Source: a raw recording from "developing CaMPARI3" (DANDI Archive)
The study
CaMPARI is a fluorescent calcium sensor that violet light converts permanently from green to red while calcium is high. Its fluorescence also dims reversibly when it binds calcium. The authors expressed CaMPARI1 and candidate variants in mice with viral vectors and compared them by two-photon imaging of visual cortex.

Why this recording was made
It is one of many variant tests. Living mouse phpV10-6 (P60) expresses CaMPARI1 variant 10 after retro-orbital injection of a PHP.N-capsid virus. Imaged at 950 nm, 140 µm deep by the recording's name, during visual stimulation; stimulus type and timing are not stored. Left: fluorescence (darker when calcium rises). Right: same area, fall below each pixel's 85th percentile in this clip, in noise units, white for stronger dimming. 150 frames, 0.4 s apart, 0-59.6 s; each averages 12 raw frames, with smoothing in time and space. It is a cropped excerpt (raw frames 2284-4083 of 9640), placed with the help of the authors' traces, so not a random sample. No motion or bleaching correction is stated; noise, movement, bleaching, stray light or vessel shadows can also show on the right. Scale not recorded; the picture may be rotated or mirrored.

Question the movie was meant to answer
Does the sensor's fluorescence change during the recording, and if so where, when and how reversibly?

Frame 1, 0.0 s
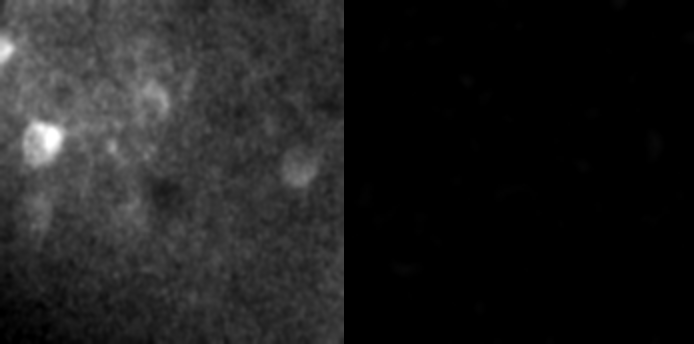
These are probably neurons of upper layer 2/3 in the visual cortex of a living mouse, given the stated 140 µm depth, filled with a CaMPARI1 variant delivered by virus. When such a neuron fires, calcium enters through voltage-gated channels. In CaMPARI, calcium-bound calmodulin then grips its partner peptide and dims the attached fluorophore, and brightness returns as the cell pumps calcium out and the sensor lets go. Activity should therefore appear as a transient darkening, and the test is whether variant 10 dims visibly during visual stimulation, in which cells, and how quickly it recovers.

A few cell bodies stand out: one very bright soma, another cut by the field edge, a fainter ring-shaped soma and a dim round one far across the field. The ring fits sensor kept largely out of the nucleus, as CaMPARI1 is designed to be. The haze between them is probably neuropil, with out-of-focus light. Brightness differences may reflect expression or focus as much as resting calcium.

The dimming map is almost empty, so the somata and neuropil start close to their own bright levels for this clip, consistent with low calcium. That baseline is relative, so it does not prove silence, and slow bleaching would also make early frames look undimmed.

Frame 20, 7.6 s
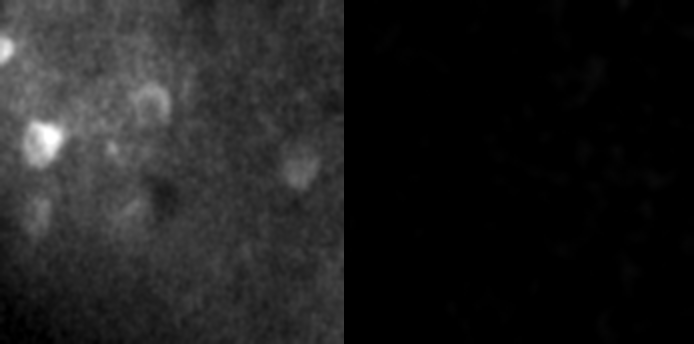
No cell shows a clear calcium response in these 7.6 s. The very bright soma, the ring-shaped soma and the dim round one all hold their brightness to within frame-to-frame flicker, and none appears as a cell-shaped patch in the dimming map. Calcium in these cell bodies therefore probably stayed near rest, although a few isolated spikes could be too weak for this sensor to show above the noise.

From about 5 s, faint patchy dimming gathers in the neuropil on the side of the dim round soma, without outlining that cell. Weak shared activity in axons and dendrites could do this, but so could noise, slight bleaching or a small shift in depth, and it is too faint to call a response. The ring-shaped soma shows its dark centre more completely at times, which supports sensor being kept out of the nucleus; its changing outline probably reflects slight tissue movement through the focal plane rather than calcium.

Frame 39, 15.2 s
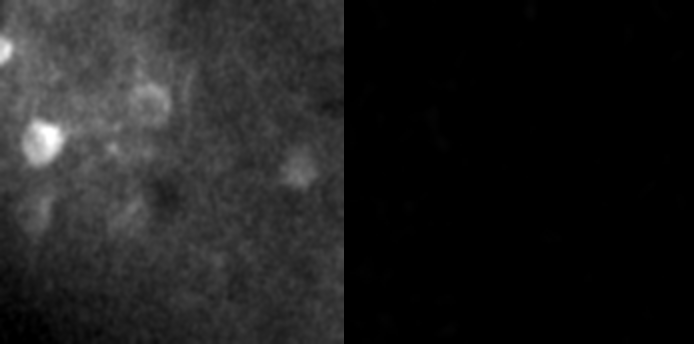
The neurons remain without a detectable calcium response through 15.2 s. The very bright soma, the ring-shaped soma and the dim round one keep their brightness within flicker, and no cell-shaped dimming appears. If a stimulus fell in this window, it did not drive these somata strongly enough for variant 10 to report it, though the stimulus timing is unknown.

The faint dimming of the neuropil near the dim round soma thins out after about 10 s and is nearly gone by 15.2 s. Because it recovers, steady bleaching is an unlikely cause; brief weak activity, noise or a small depth shift all remain possible.

The very bright soma keeps a dimmer region on one side beside a brighter cap, probably an off-centre nucleus with less sensor than the cytoplasm. Because this pattern stays put, it reflects where the sensor sits in the cell rather than a local rise in calcium.

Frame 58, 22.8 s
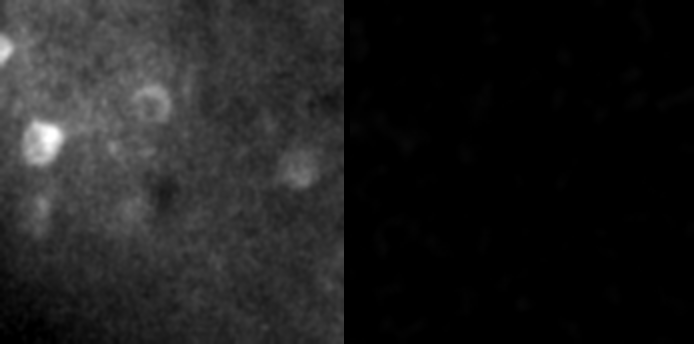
The neurons still show no clear calcium response through 22.8 s, although two may be starting to change. The ring-shaped and dim round somata vary only as much as neighbouring frames do. The very bright soma slips about 2% below its starting brightness, and the soma at the field edge about 4%, both gradually from about 16 s. A slight rise in calcium would fit, but so would slow bleaching or a small depth change, and the dimming map outlines neither cell. The neuropil is nearly steady, so there is no obvious field-wide bleaching, and the quiet stretch still gives a usable baseline against which a later dimming could be judged.

A small dark patch beside one of the faint, blurred somata persists throughout. Because it does not come and go, it is not a calcium transient; it is probably a blood vessel or an unlabelled cell body, neither of which would contain sensor. The very bright soma's faint extension toward the ring-shaped cell is probably the base of a dendrite, and it comes and goes too irregularly to read as signalling.

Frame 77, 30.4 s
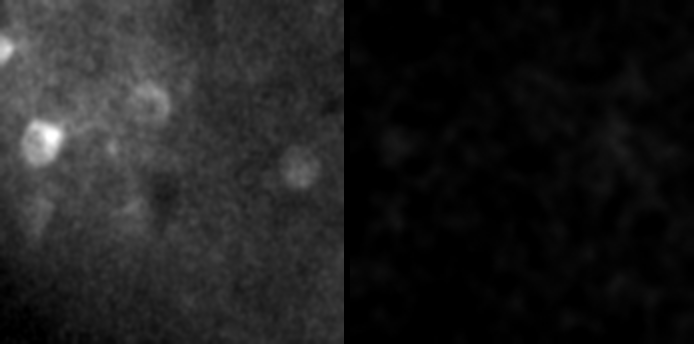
The very bright soma probably has a calcium rise here, the first cell-shaped dimming in the clip. It emerges from about 24 s and is deepest at 26.4 to 27.2 s, when the soma has lost about 11% of its recorded brightness. It then recovers only about halfway, levelling off at 29.6 to 30.4 s. A short burst of spikes would fit: calcium enters, variant 10 dims, then calcium is pumped out and the sensor releases it over a few seconds. The partial return argues against bleaching as the whole cause.

The dimming fills the soma instead of forming a crescent at one edge, so a sideways shift is unlikely. The soma at the field edge dims by a similar fraction, about 10%, reaching its lowest slightly earlier, near 26 s, and also partly recovering. Shared drive is possible.

The neuropil across the whole field dims too, by about 3% at 26 to 27 s, and stays down at 30.4 s. The ring-shaped and dim round somata lose about as much as their surroundings. Neuropil activity, a slight depth change or altered blood volume could dim everything together, but the bright and edge somata lose far more than this background.

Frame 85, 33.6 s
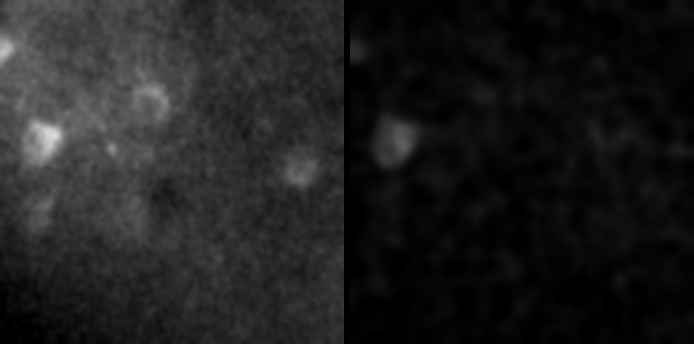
The very bright soma is probably having a larger calcium rise than its earlier one, starting before that one has fully cleared. Dimming restarts faintly at about 31.2 to 31.6 s, takes the cell's shape by 32.4 s and deepens to 33.6 s, when the soma has lost about 17% of its starting brightness. Repeated spiking would fit: calcium enters faster than pumps clear it, so more sensor molecules bind calcium and dim. Slow sensor binding and the temporal smoothing could also stretch the onset over these two seconds.

Dimming spans the soma but is strongest in the bright cap, where more sensor probably makes the loss easier to detect. The soma at the field edge dims again from about 31.6 s and is down about 15% by 33.6 s, nearly as much as the bright cell, perhaps from shared drive. The ring-shaped and dim round somata and the neuropil sink slowly together by a smaller amount, without a cell-shaped patch. That background loss could be neuropil activity, a slight depth drift or more blood absorbing light, and it adds to the bright soma's dimming without explaining most of it. Recovery has not begun.

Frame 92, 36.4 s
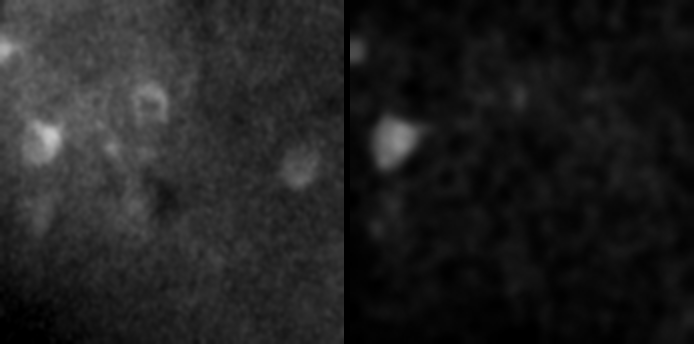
The very bright soma probably receives a second wave of calcium before clearing the first. Its dimming holds or eases slightly from 33.6 to 35.2 s, then climbs to its strongest yet at 36.4 s, when the fluorescence is also visibly darker. Renewed spiking would fit: calcium enters while some sensor is still calcium-bound, so the losses add up. Dimming now fills the soma more evenly and reaches the tapered process toward the ring-shaped cell, as expected if calcium also rises in the base of a dendrite.

The soma at the field edge follows the same course, holding and then dimming further by 36.4 s, so the two cells may share input. The neuropil, the blurred structure beside the bright soma and the ring-shaped and dim round somata also keep dimming, by smaller amounts. A common cause therefore acts on the whole field: neuropil activity, a slow depth drift or a change in blood volume. The bright and edge somata lose well over twice the background's fraction, which is the best evidence that they have their own calcium rise. Recovery from this larger event has not yet been seen.

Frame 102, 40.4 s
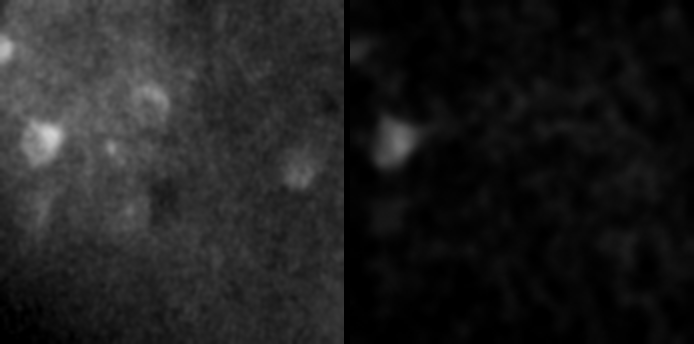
The very bright soma's calcium signal probably peaks and then starts to clear, giving the first view of recovery from the large event. Its dimming climbs quickly to a maximum near 37.6 s, when the cell has lost about 30% of its starting brightness. It then eases steadily: a little over a quarter of the loss is regained by 39.6 s and about 40% by 40.4 s, as the bright cap returns. Spiking probably slowed or stopped, letting pumps and exchangers remove calcium while the sensor released what it held. CaMPARI1 is known for slow calcium unbinding (PMC6202339), so the fall in calcium itself may be faster than the brightening. Bleaching cannot explain a return.

The tapered process peaks slightly ahead of the soma and fades faster, fitting quicker calcium clearance from a thin dendrite base. The soma at the field edge peaks at about the same time, down about 25%, and regains a similar share by 40.4 s, so shared input is plausible. The neuropil dips and partly recovers with them, even far from any labelled soma, so a weaker field-wide component rides on this event. The dim round and ring-shaped somata mainly follow that background.

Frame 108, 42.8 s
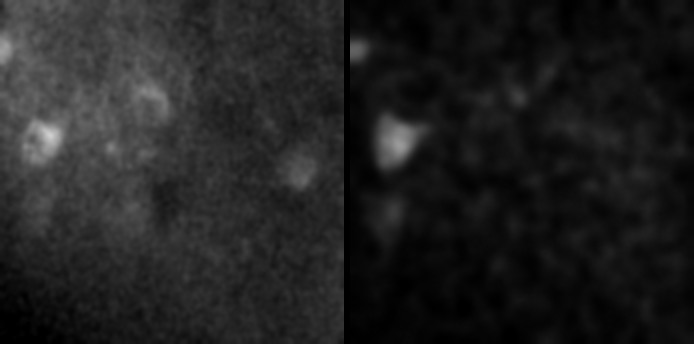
The very bright soma probably stops clearing calcium before reaching baseline and begins another rise. Its dimming bottoms out at 40.4 to 40.8 s, edges up to a plateau through 42.4 s, then strengthens clearly at 42.8 s, again reaching into the tapered process. Renewed spiking would fit, with new calcium adding to what the pumps have not yet removed. Full recovery of the large event is therefore still unseen.

The soma at the field edge dims again from about 41.2 s, ahead of the bright cell's clear rise, so any shared input does not act on both with the same timing. The tapered process and the blurred structure beside the bright soma also dim from about 41 s.

The surrounding neuropil dims over the same seconds, and a streak appears beside the ring-shaped soma along its edge. The bright soma's interior looks more patterned, which could mean a slight change of depth, although the cells keep their positions. A depth change, neuropil activity or altered blood volume could each supply the shared part of the dimming, but the bright soma's loss remains much larger than its surroundings'.

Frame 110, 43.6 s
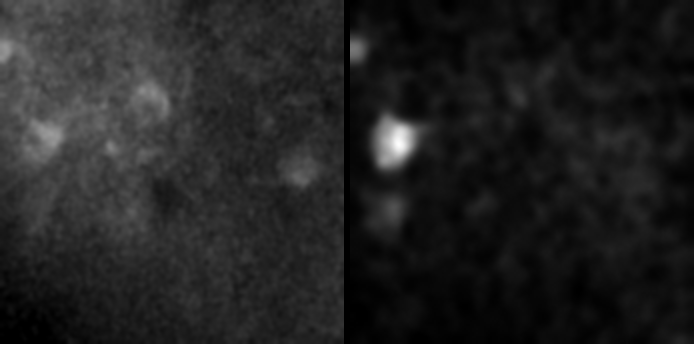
The very bright soma probably takes in calcium faster than it can clear it, as dimming that began to strengthen at 42.8 s now climbs steeply through 43.2 and 43.6 s. The cell is clearly duller in the fluorescence too, about 31% below its starting brightness, with its bright cap reduced toward the level of the ring-shaped soma. A renewed burst of spikes arriving on leftover calcium would fit, with more sensor molecules binding and dimming at each step.

The tapered process dims with the soma at first, then levels off at 43.2 to 43.6 s while the soma is still climbing. A thin dendrite can reach its peak and clear calcium sooner than a soma, though a small displacement could look similar.

The soma at the field edge dims further as well, reaching about a quarter below its start, and so does the blurred structure beside the bright soma. The neuropil dips at the same time across the field, and the dim round soma follows it without a patch of its own. Part of this rise is therefore common to the whole field, from shared activity, focus or blood volume; the excess in the bright and edge somata is what best fits calcium in those cells.

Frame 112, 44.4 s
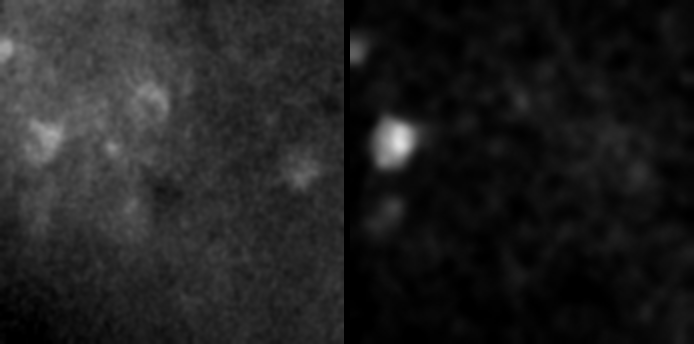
The very bright soma's calcium signal probably peaks at about 43.6 to 44.0 s and has begun to clear by 44.4 s. Its dimming barely changes over the first step, then eases, most clearly where it was strongest, as the cell's bright cap starts to return in the fluorescence. Spiking probably slowed, so pumps and exchangers began to outpace calcium entry and some sensor let go of its calcium. Most of the soma is still clearly dimmed, so this is only the start of a second recovery.

The tapered process fades faster than the soma, losing about a fifth of its dimming while the soma loses a tenth, though it still stands out from its surroundings. Faster clearance from a thin dendrite would fit. The soma at the field edge and the blurred structure beside the bright cell ease too, and the neuropil recovers with them, which fits either waning shared activity or a field-wide change such as tissue settling or blood volume returning. The dim round soma shows no response distinct from its surroundings.

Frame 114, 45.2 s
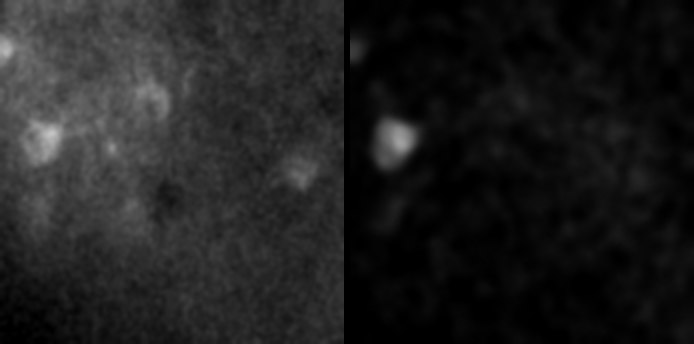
The very bright soma keeps clearing calcium, probably because spiking has stayed low enough for pumps and exchangers to outpace entry. Its dimming falls in both steps, leaving roughly three quarters of the 44.4 s level by 45.2 s, and the cell brightens in the fluorescence. The loss spans the whole soma, as expected if calcium falls throughout the cytoplasm and the sensor releases it. The side with the bright cap remains the most dimmed, probably because more sensor there makes the remaining loss easier to detect. This is a second partial recovery, with baseline still not reached.

The soma at the field edge recovers by a similar share and the blurred structure beside the bright cell somewhat more, though both remain about a tenth or more below their starting brightness. The tapered process and the neuropil brighten over the same steps. Waning shared activity would fit, but so would a field-wide change: a thin process beside the ring-shaped soma becomes visible by 45.2 s, so a small depth shift may contribute to the apparent recovery.

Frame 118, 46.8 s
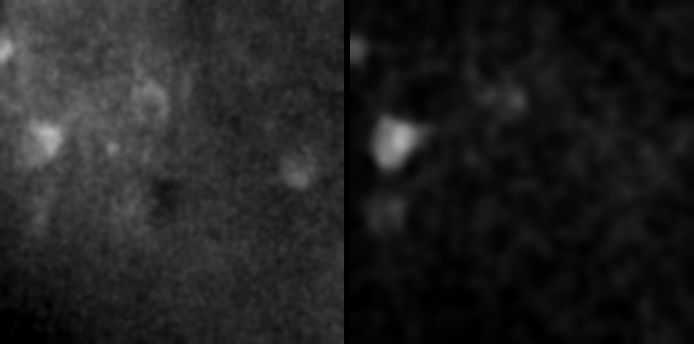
The very bright soma probably stops clearing calcium and starts another rise from a partly loaded state. Its dimming eases slightly to a low at about 45.6 to 46.0 s, when it is still about 20% below its starting brightness, then strengthens through 46.8 s and spreads back into the tapered process. Renewed spiking would fit, with fresh calcium entering before the pumps have restored baseline, so full recovery is still unseen.

The ring-shaped soma now dims further, faintly from 45.6 s and more clearly by 46.4 to 46.8 s. Unlike its earlier edge streaks, this loss roughly follows the ring, where the sensor sits, and exceeds the loss around it, so a weak calcium rise is possible. The soma at the field edge and the blurred structure beside the bright cell also dim again by 46.8 s, while the dim round soma shows no clear patch.

The neuropil near these cells dims at the same time, so shared input could explain the pattern, but so could a depth shift: the bright soma changes from a ring to a one-sided cap, and the thin process beside the ring-shaped soma fades.

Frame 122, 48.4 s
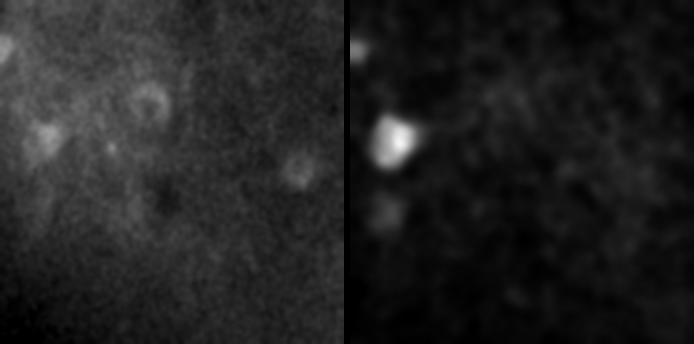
The very bright soma's calcium rise continues, probably because renewed spiking still brings calcium in faster than pumps and exchangers remove it. Its dimming strengthens at every step from 46.8 to 48.4 s, most in the bright cap, and the cell is clearly duller in the fluorescence. Starting from a partly loaded state, each new burst could keep more of the sensor calcium-bound. The tapered process has already levelled off by 47.2 s and holds while the soma's loss grows, so dendritic calcium is not simply following the soma, or the process is shifting slightly in focus.

The soma at the field edge dims progressively as well, again fitting shared input. The blurred structure beside the bright cell also dims a little further.

The ring-shaped soma's weak dimming fades into diffuse haze while its ring becomes clearer, so the possible calcium rise there is not sustained. The dim round soma shows no dimming patch. The neuropil continues to sink slightly, so part of the bright soma's loss is again common to the field.

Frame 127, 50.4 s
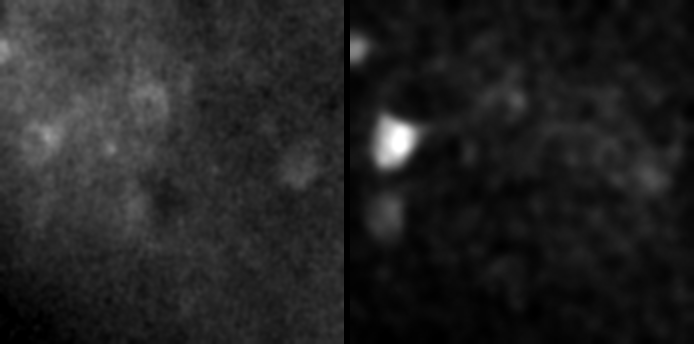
The very bright soma probably holds a high calcium load as this rise levels off, with entry and clearance close to balanced. Its dimming strengthens until about 49.6 s, then changes little through 50.4 s, when the cell has lost about 35% of its starting brightness, its deepest loss so far. The map is nearly saturated over the bright cap, but the fluorescence itself also levels off. Dimming deepens along the tapered process to 49.6 s, as expected if calcium rises there too. The soma at the field edge reaches its own deepest loss at 49.6 s, about 32%, and has begun to ease by 50.4 s. The blurred structure beside the bright cell dims slightly more.

The dim round soma now shows its first dimming patch, from 49.6 s, and the ring-shaped soma dims along one edge. The neuropil is at its lowest too, about a tenth below its start, and these two cells lose only slightly more than their surroundings. A common change in focus, blood volume or neuropil activity could explain most of their loss, with a weak calcium rise in the dim cell also possible. The bright and edge somata lose far more than the field does. Recovery of the bright cell has not begun.

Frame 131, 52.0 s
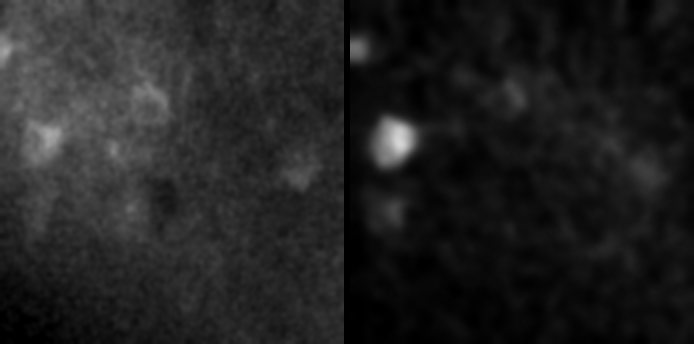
The very bright soma probably starts to clear its calcium load, as spiking slows and pumps and exchangers outpace entry. Its dimming barely changes from 50.4 to 50.8 s, eases from 51.2 s and falls at each later step, with the cell visibly brighter in the fluorescence by 52.0 s. The whole soma is still clearly dimmed, so this is only early recovery, with sensor releasing calcium gradually. The tapered process keeps its dimming until about 51.2 s and has lost much of it at 52.0 s, sooner than the soma, though its weak signal also reaches the noise sooner.

The blurred structure beside the bright cell and the soma at the field edge recover a little as well. The dim round soma's faint patch is strongest at 50.8 to 51.2 s and weakens by 52.0 s, and the ring-shaped soma keeps just a weak edge streak. The neuropil brightens over the same seconds, so a field-wide change, whether waning activity, focus or blood volume, contributes to the apparent recovery.

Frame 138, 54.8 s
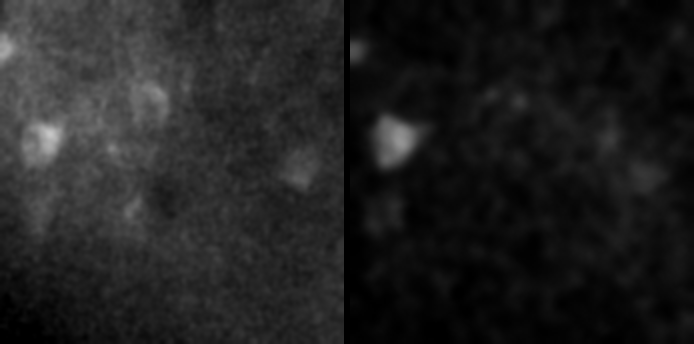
The very bright soma keeps clearing its calcium load, but with a pause. Its dimming falls to about 52.8 s, hardly changes until about 54.0 s, then falls again, leaving roughly four fifths of the 52.0 s level by 54.8 s while the bright cap returns in the fluorescence. Low-rate spiking that briefly balanced clearance could explain the pause; pumps and exchangers strained by repeated loads would more likely slow the whole decline. Baseline has not been reached.

The soma at the field edge and the blurred structure beside the bright cell also recover, with a similar pause near 53 to 54 s.

The tapered process recovers strongly at 52.4 to 52.8 s, then dims again to 54.0 s while the soma pauses. Fresh calcium entry that reached the dendrite base as well as the soma would fit, although the process may also move in and out of focus. The ring-shaped soma's edge streak breaks into faint spots, and the dim round soma's weak patch fades and returns, so neither shows a convincing response of its own.

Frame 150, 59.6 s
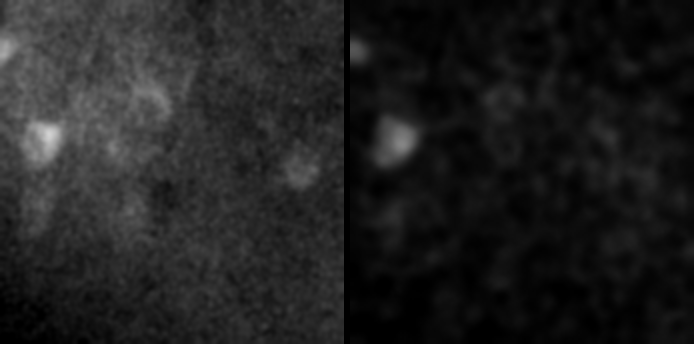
The very bright soma clears more of its calcium load, then probably begins another small rise before reaching baseline. Its dimming falls to roughly four fifths of the 54.8 s level by 56.0 s, wavers slightly, reaches its lowest at 58.0 to 58.4 s, then strengthens through 59.6 s. Light renewed spiking would fit, with fresh calcium adding to what pumps have not removed. The cell ends about 20% below its starting brightness.

The soma at the field edge is weakest near 55.6 s, then dims again by 56.8 to 57.2 s while the bright soma changes little, which weakens the case for tightly shared input. The tapered process, the blurred structure and nearby neuropil dip with the edge soma, so a local or field-wide change may contribute. The ring-shaped soma shows only a faint ring-shaped loss at the end. The dim round soma shows no convincing response.

Variant 10's dimming therefore appears strong and repeatedly but only partly reversible in the bright soma, with a nearly equal fractional loss in the soma at the field edge. The neuropil also ends about 7% below its start, so the remaining loss is not only lingering calcium: a lasting field-wide change, from focus, blood volume or some bleaching, is part of it.

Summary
These mouse visual cortex neurons express a CaMPARI1 variant that dims when calcium entering during spiking binds it, and brightens as pumps and exchangers clear calcium and the sensor unbinds. Until about 24 s, no soma responded clearly. The very bright soma then probably had a small rise, down about 11% at 26 to 27 s, which recovered only halfway by 30 s.

From about 31.5 s, its dimming grew in waves to a 30% loss near 37.6 s, then regained about 40% of that by 40.4 s. A second large rise peaked at 43.6 to 44.0 s and eased until about 46.0 s. A third reached a 35% loss at 49.6 to 50.8 s, declined with a pause at 53 to 54 s, and strengthened slightly by 59.6 s. Repeated spiking onto uncleared calcium would fit.

The soma at the field edge followed nearly the same course with almost the same fractional loss, up to about 32%. The blurred structure beside the bright cell lost up to about 20%. The ring-shaped and dim round somata lost about 15%, little more than the neuropil, which itself dimmed by about a tenth across the whole field, in step with the bright cell. The cells hardly moved sideways, so displacement explains little, but a slight depth change is not excluded.

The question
Partly answered. Fluorescence does change, most strongly in the very bright and edge somata: the bright soma is brightest before 20 s, much darker at 37.6, 43.6 and 50.4 s with cell-shaped dimming, and partly recovered at 59.6 s. Reversibility is clear in direction, because both cells brighten after each peak, but never complete: the bright soma recovers about half of its small first event and ends about 20% down.

A calcium response is the best explanation for the excess loss in these two somata. The shared part is not simple bleaching, which would not wait 24 s and then partly reverse in steps. Neuropil calcium, a depth change or blood volume could cause it; in mouse visual cortex, calcium-insensitive GFP also dims under two-photon imaging when gratings appear (PMC12119086). It prevents exact amplitudes and recovery times. Without stimulus timing, the movie cannot show that vision drove the responses.

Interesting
First, the bright soma shifts from about 24 quiet seconds to more than 30 seconds of repeated rises, and the whole field begins dimming at the same time. This could be a change in brain state that alters activity and blood volume together, tuning to later stimuli, or a depth change. I am confident of the coincidence, not the cause. Aligning the full recording with stimulus and running records, with a calcium-insensitive reference dye, would separate these.

Second, the soma at the field edge tracks the bright cell closely but not exactly: it often dims slightly earlier, and around 57 s it dims while the bright one changes little. Partly shared input is plausible, with low to moderate confidence because the field-wide component also links them. Removing that component with the reference dye, over the full field, would test it.

Third, the third decline is slower overall than the first two, largely because it pauses at 53 to 54 s, when the tapered process dims again. Brief renewed spiking is my favoured guess, with low to moderate confidence; strained calcium clearance or slow sensor unbinding could add to it. Controlled spike trains with a second calcium indicator would distinguish them.

